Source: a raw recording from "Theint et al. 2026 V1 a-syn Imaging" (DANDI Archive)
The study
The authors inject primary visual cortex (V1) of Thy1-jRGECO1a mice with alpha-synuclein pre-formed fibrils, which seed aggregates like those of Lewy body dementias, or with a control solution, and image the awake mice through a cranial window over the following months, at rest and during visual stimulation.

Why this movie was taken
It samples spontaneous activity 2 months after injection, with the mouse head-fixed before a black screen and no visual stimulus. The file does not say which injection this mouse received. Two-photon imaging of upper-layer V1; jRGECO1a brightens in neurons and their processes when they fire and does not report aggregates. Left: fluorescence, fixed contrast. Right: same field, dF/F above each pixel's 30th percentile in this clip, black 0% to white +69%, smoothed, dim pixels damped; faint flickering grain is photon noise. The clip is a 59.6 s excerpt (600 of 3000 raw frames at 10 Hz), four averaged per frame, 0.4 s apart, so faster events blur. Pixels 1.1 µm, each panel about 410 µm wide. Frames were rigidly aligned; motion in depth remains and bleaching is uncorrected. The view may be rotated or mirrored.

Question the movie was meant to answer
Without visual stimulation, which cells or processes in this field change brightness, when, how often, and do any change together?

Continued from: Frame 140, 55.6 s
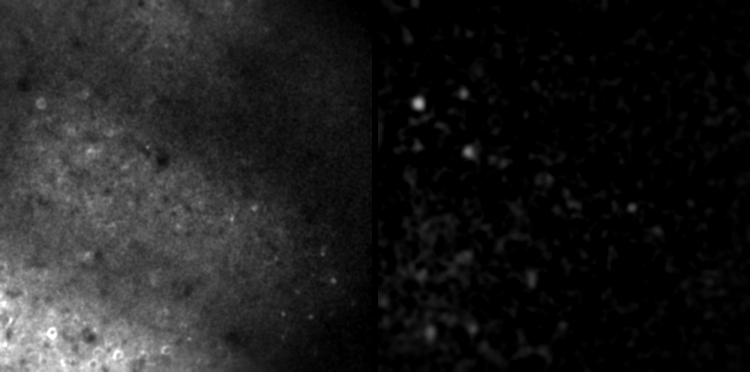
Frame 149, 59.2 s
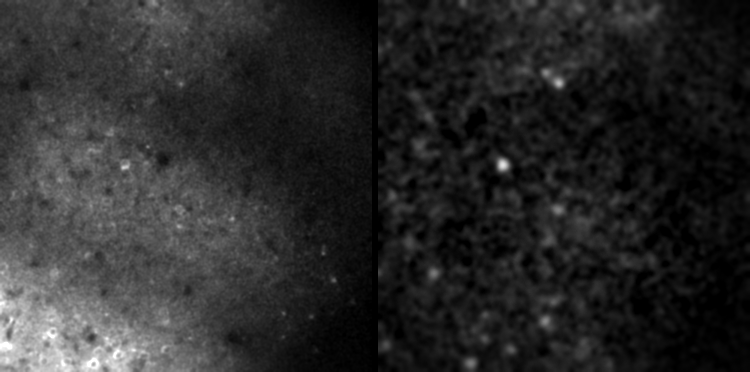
V1 passes through a weak broad rise in excitatory input, falls nearly silent, then enters two quick pulses as the clip ends, and largely different neurons fire each time. Neuropil starts lifting by 56.0 s as the brightest soma from 55.6 s fades. It is raised at 56.8 s, with an edge soma brightest, and a different mid-field soma is bright at 57.2 s as it falls. Neuropil is nearly absent from 57.6 to 58.0 s. The next rise appears within 0.4 s at 58.4 s with three scattered somata, eases at 58.8 s, and returns at 59.2 s, strongest on the side away from the labelled corner. By then those somata have faded, and a mid-field soma and two spots about 20 µm apart stand out.

One upper mid-field soma is bright at 55.6 and 56.0 s, absent at 56.8 s and back at 57.6 s as neuropil collapses, which suggests two bursts outside the broad rise. The brightest soma at 59.2 s also fired during earlier broad rises at 2.0, 14.4 and 50.4 s, so it may be well coupled to shared input. Such input, perhaps arousal-linked, probably biases who fires without fixing a stable group.

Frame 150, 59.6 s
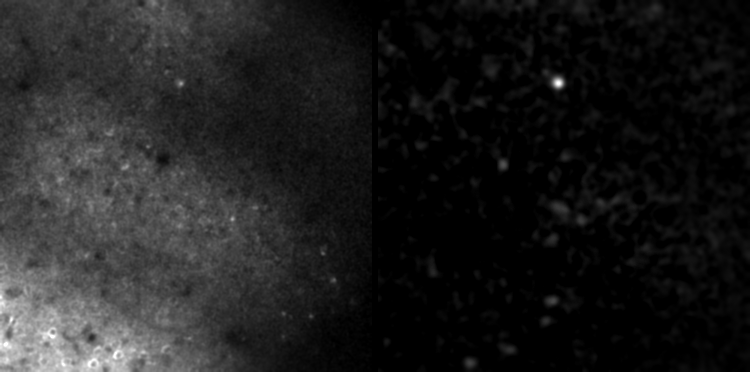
The last pulse of excitatory input ends as the clip does, while one neuron or process keeps strengthening. Neuropil falls almost to baseline within 0.4 s and the mid-field soma that was brightest at 59.2 s drops to a faint trace, as jRGECO1a allows when spiking stops. The corner rings, dark gaps and constant small spots near the dim side stay as they were, so this collapse is probably a real end of input rather than a change of plane.

The two spots about 20 µm apart now separate: one nearly disappears and the other becomes the field's brightest. That fits further spiking on local drive after shared input fades, and it was already raised at 59.2 s.

Across this minute, broad rises recur about twenty times at irregular intervals with changing participants, and only the one peaking at 32.4 s comes with a clear shift in depth. Brief transients in cells whose neighbouring rings stay steady remain the firmest evidence of firing.

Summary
Sensor-labelled neurons in upper-layer V1 fire sparsely in this awake mouse, on top of brief, irregular rises in neuropil, which probably reflect shared synaptic input. Spikes admit calcium, jRGECO1a brightens, and the signal fades quickly as calcium is cleared (somatic half-decay about 0.11 to 0.18 s in Thy1-jRGECO1a mice, PMC6181368). About twenty rises occur, including 2.0, 3.2, 5.6, 9.2, 12.0, 14.4, 18.8, 20.8, 25.2, 31.6 to 32.4, 36.8, 38.4, 40 to 42, 46.8, 50.4, 54.8 and 59.2 s. Neuropil was lowest at 20.4, 30.0, 34.4 and 53.2 s. Most rises span the field; a few, as at 25.2 and 46.8 s, are strongest on one side.

The clearest group event, about ten somata at 25.2 s, dissolved cell by cell by 26.8 s. Other neurons fired off the shared signal, including one corner cell from 38.0 to 39.6 s and a single spot brightening as the field quietened at 59.6 s. Recurrent or arousal-related input probably biases who fires, while local input sets individual timing. Only the surge peaking at 32.4 s coincided with a clear shift in depth, so its size is uncertain.

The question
Largely answered for the brighter half of the field. Individual somata and small spots mostly brighten for 0.4 to 0.8 s, and a typical active one does so about three times in the minute. The firmest examples have steady rings nearby: neighbours at 8.0 to 9.2 s and corner flares at 44.8 and 53.6 s. An edge cell fired for about a second at 11.2 and 17.6 s and stayed bright from about 31.2 to 34.0 s.

Some change together: the group at 25.2 s, the cluster at 46.8 s, and a pair almost 400 µm apart at 11.2 and 17.6 s and more weakly at 31.2 and 38.8 s. Membership is loose. The dim side, and events faster than 0.4 s, remain unresolved. Treatment effects cannot be judged.

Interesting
1. Some cells follow the population and others do not. Leaving out the shifted period near 32 s, 17 of the 75 strongest spots correlate with neuropil more than about 90 µm away beyond time-shifted chance, where about four are expected, though weakly (r at most about 0.3). One mid-field spot instead fires mainly in troughs. Moderate confidence in the spread, low for any one cell. Test: repeat over all 3000 frames.

2. Neuropil pulses across the field within a second, yet constant spots do not follow, so illumination is not the cause. Coherent neuropil signals over at least 200 µm are known in mouse V1 (PMC5519560). Two other clips, from another mouse and from this mouse a month later, show a similar number of pulses. Whether movement or arousal drives them is unknown. Test: record running and pupil size, with a calcium-insensitive second fluorophore.

3. Small spots near the dim side stay bright throughout. They could be sensor held in lysosomes, which is reported in Thy1-jRGECO1a lines (PMC6181368), lipofuscin, or inactive processes. Their constancy is fairly sure, their identity a guess. Test: emission spectra, unlabelled littermates and LAMP1 staining, compared between injections.

